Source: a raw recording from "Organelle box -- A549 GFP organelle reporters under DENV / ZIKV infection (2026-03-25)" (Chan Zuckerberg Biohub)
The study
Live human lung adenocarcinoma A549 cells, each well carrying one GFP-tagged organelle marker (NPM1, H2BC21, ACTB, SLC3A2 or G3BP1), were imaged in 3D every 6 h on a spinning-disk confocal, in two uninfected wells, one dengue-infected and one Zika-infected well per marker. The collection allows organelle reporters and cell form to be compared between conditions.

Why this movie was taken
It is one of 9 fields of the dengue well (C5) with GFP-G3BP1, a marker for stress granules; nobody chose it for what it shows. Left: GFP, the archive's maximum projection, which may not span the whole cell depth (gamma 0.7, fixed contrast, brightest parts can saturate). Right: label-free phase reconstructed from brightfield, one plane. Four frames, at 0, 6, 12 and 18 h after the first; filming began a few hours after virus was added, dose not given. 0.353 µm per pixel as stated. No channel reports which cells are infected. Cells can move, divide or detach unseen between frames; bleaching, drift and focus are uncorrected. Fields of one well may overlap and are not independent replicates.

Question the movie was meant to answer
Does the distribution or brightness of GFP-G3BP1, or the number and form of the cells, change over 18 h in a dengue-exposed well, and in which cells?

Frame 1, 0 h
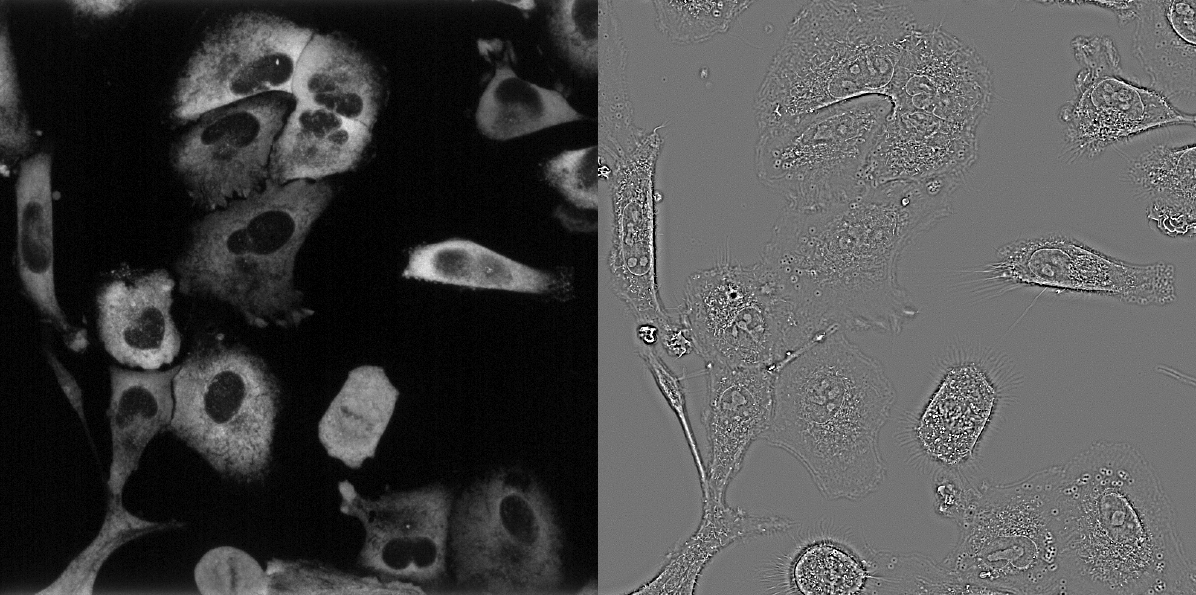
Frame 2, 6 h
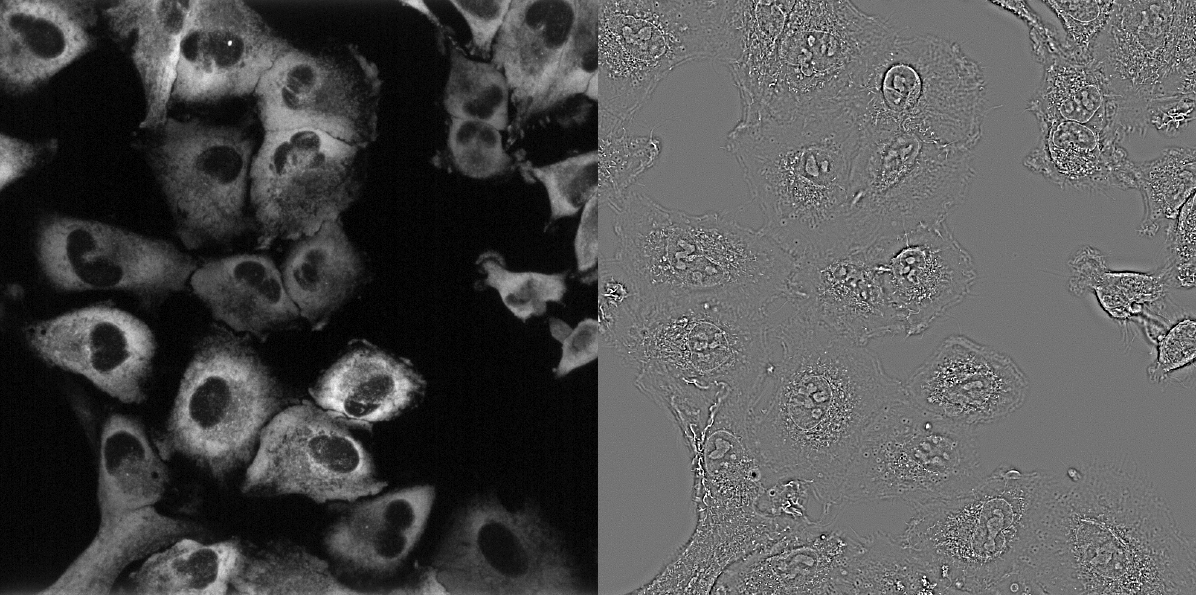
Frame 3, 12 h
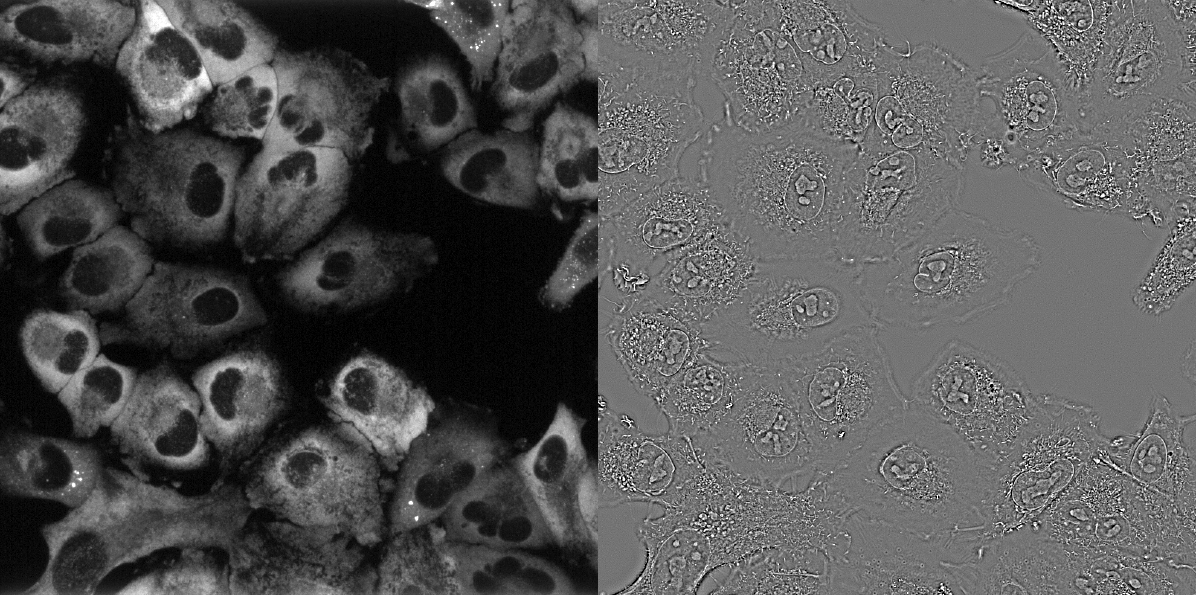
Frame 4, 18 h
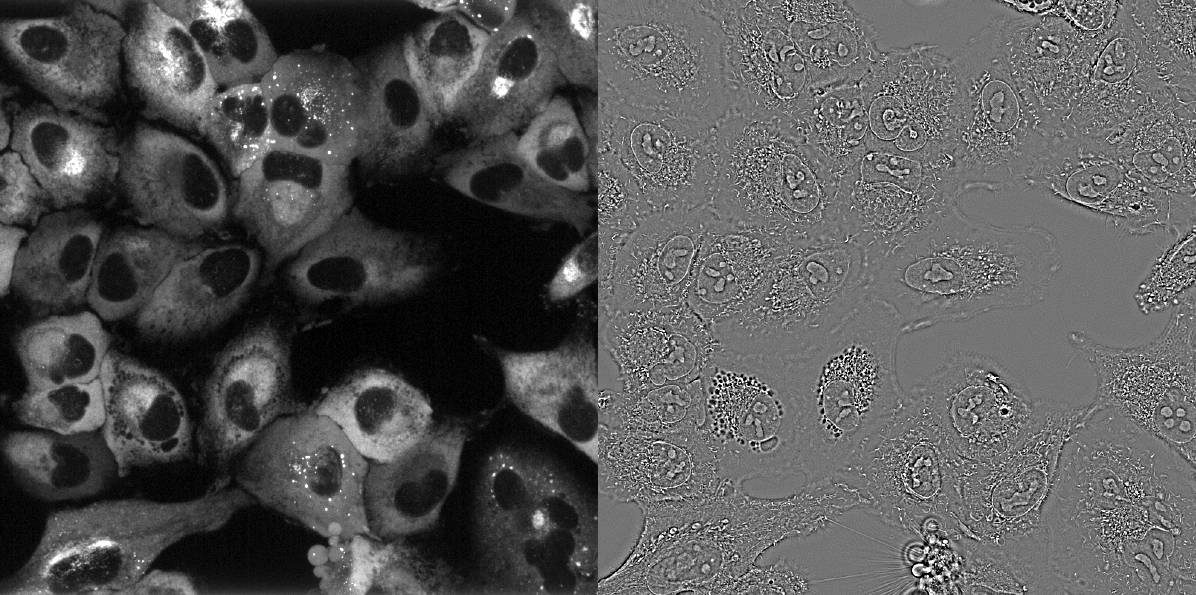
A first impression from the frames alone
G3BP1 packs into a one-sided juxtanuclear mass late in the dengue well. Between 12 and 18 h several cells concentrate GFP-G3BP1 into a dense, grainy mass beside the nucleus, about 5 to 10 µm across. Classical stress granules are usually many dispersed, micrometre-sized foci, so this form is atypical. Most of these cells showed no punctate stage at 12 h, although 6 h sampling could miss one. Flaviviruses build a perinuclear ER-derived replication compartment, and dengue RNA can bind G3BP1, so recruitment there is possible. An aggresome of misfolded reporter or crowding around the Golgi could look the same. Notes say an uninfected cell had a small patch, which argues for caution.

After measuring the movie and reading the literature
Stress-granule protein piles beside nuclei in virus wells
After 18 h of filming, about 8 of roughly 35 cells in one dengue-exposed field had packed a stress-granule protein into a dense, grainy patch beside the nucleus; the two uninfected fields showed one such patch by eye, and whether the virus causes it is untested.

No test here shows which cells are infected or what the masses contain; stains for viral RNA, ER and centrosome, and the 3D stack, are not available. What follows separates what is seen from what is inferred.

G3BP1 is normally spread through the cytoplasm and under stress condenses into many small granules. In this dengue-exposed field, about 8 of roughly 35 cells at 18 h instead carry one dense, grainy mass on one side of the nucleus (counted by eye). Seven measure 4.5-10.7 µm across, with peaks several times the surroundings, mostly clipped. An object count is 0, 0, 0, 7 over the frames while mean GFP stays flat, so exposure did not create it.

The form is less separate from stress granules than first reported. One mass cell had puncta at 12 h, another holds both at 18 h, and one cell seems to enlarge a faint disc. In the other virus fields the detector finds 8, 4 and 6 objects against 1 and 2 uninfected, but only 4 of 8 in DENV_0 and 2 of 4 in DENV_5 are compact masses; the rest are puncta clusters or bright edges. A stricter threshold removes the contrast (3, 2, 1, 0 against 1, 0), and the detector missed a real uninfected patch. That patch overlaps the small masses in width. The case for a difference between wells therefore rests mainly on unblinded viewing of four virus and two uninfected fields, with one well per virus.

The best reading, at about even odds, is gathering at the flavivirus replication compartment. Zika and dengue collect ER into perinuclear compartments. In A549, West Nile and Zika vesicles move to one side of the nucleus over the first day and gain aggresome features. G3BP1 joins Zika replication complexes in Huh7. Against it, four of seven masses are smaller than published compartments, dengue RNA/G3BP1 overlap in print is punctate, and G3BP1 is excluded from another virus's organelle. Clustered stress granules are the main rival. A maximum projection cannot add signal through depth but could overlay granules at several depths, so one continuous mass is untested.

The record has no paper. The nearest paper opened is PMC13288479. Delayed G3BP1 granules in dengue-infected lung cells are in print (Xia 2015, seen only in a review) and may include this form. What is left as new is the live appearance between 12 and 18 h. Blind scoring of all 35 fields with dsRNA, NS3, ER and vimentin stains would settle it.

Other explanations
1. Stress granules or viral-RNA condensates clustered near the centrosome, without replication membrane: about 25%. For: one cell goes from puncta to mass, some hold both, and many objects in DENV_0, DENV_5 and ZIKV_4 are puncta clusters. Against: several masses look like a continuous mesh, but the pixel size and projection could merge granules.
2. Aggresome of misfolded protein or reporter: about 12%. For: West Nile and Zika induce aggresomes around their replication vesicles in A549, so this overlaps the best reading; an uninfected cell has a patch. Against: no inclusion in phase; rare in two uninfected fields.
3. Projection, Golgi or thickness: about 4%. A maximum projection does not add signal through depth, so thickness alone should not give several-fold peaks, and clipping hides rather than creates them. But it can overlay granules from different depths, so 'one continuous mass' is untested in 3D.
4. Well-specific stress or imaging effect: about 5%. Flat mean GFP and presence in two wells argue against; one well per virus cannot exclude it.
Remainder: unknown.

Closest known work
Nearest opened: PMC13288479 (passages). West Nile and Zika in A549: one-sided replication vesicles at the microtubule-organising centre with aggresome features; G3BP1 granules in ~30% of West Nile-infected cells at 24 hpi. Same cell line, site and rough timing; differs in virus, fixed staining, and G3BP1 reported as stress granules. The Fig. 2J caption (G3BP1, dsRNA, NS3) might show this; not viewable.
PMC6613768 (opened): G3BP1 with dsRNA and in replication complexes, Zika, Huh7, fixed; Fig. 5A caption suggests a related picture.
PMC10754076 (opened, passages): perinuclear ER compartments, Zika live, dengue too; no passage returned on G3BP1.
PMC4081823 (opened, passages): DENV-2 RNA and G3BP1 colocalise, in puncta, Huh7.
PMC10830107 (opened, passages): G3BP1-dependent viral RNA condensates; exclusion from the SARS-CoV-2 organelle.
PMC11962251 (review, opened, passages): cites Xia et al. 2015, 'Dengue virus infection induces formation of G3BP1 granules in human lung epithelial cells', as delayed stress granules. Xia was not opened and may already show this form.
Left as possibly new: only the live 12-to-18 h appearance of a one-sided G3BP1 mass in dengue-exposed A549 cells.

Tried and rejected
Two scripts failed on an import. A first detector flagged whole cells because its background included empty space; discarded. The second detector at ratio 2.0 flags bright uninfected cells, and at 3.0 it no longer separates conditions; it also mixes masses with puncta clusters and bright edges. It is support for visual scoring, not a per-cell rate. Its three uninfected hits at 2.5 fall, by position, on bright cells or crescents; they were not cropped. Scoring was not blind. Nuclear indentation was rejected as an infection marker because lobed nuclei are common in uninfected cells. uninfected1_3 could not be opened (limit); DENV_7, ZIKV_1 and uninfected2_7 were not opened. An earlier wording that the uninfected patch is smaller and dimmer was withdrawn: that was not measured.

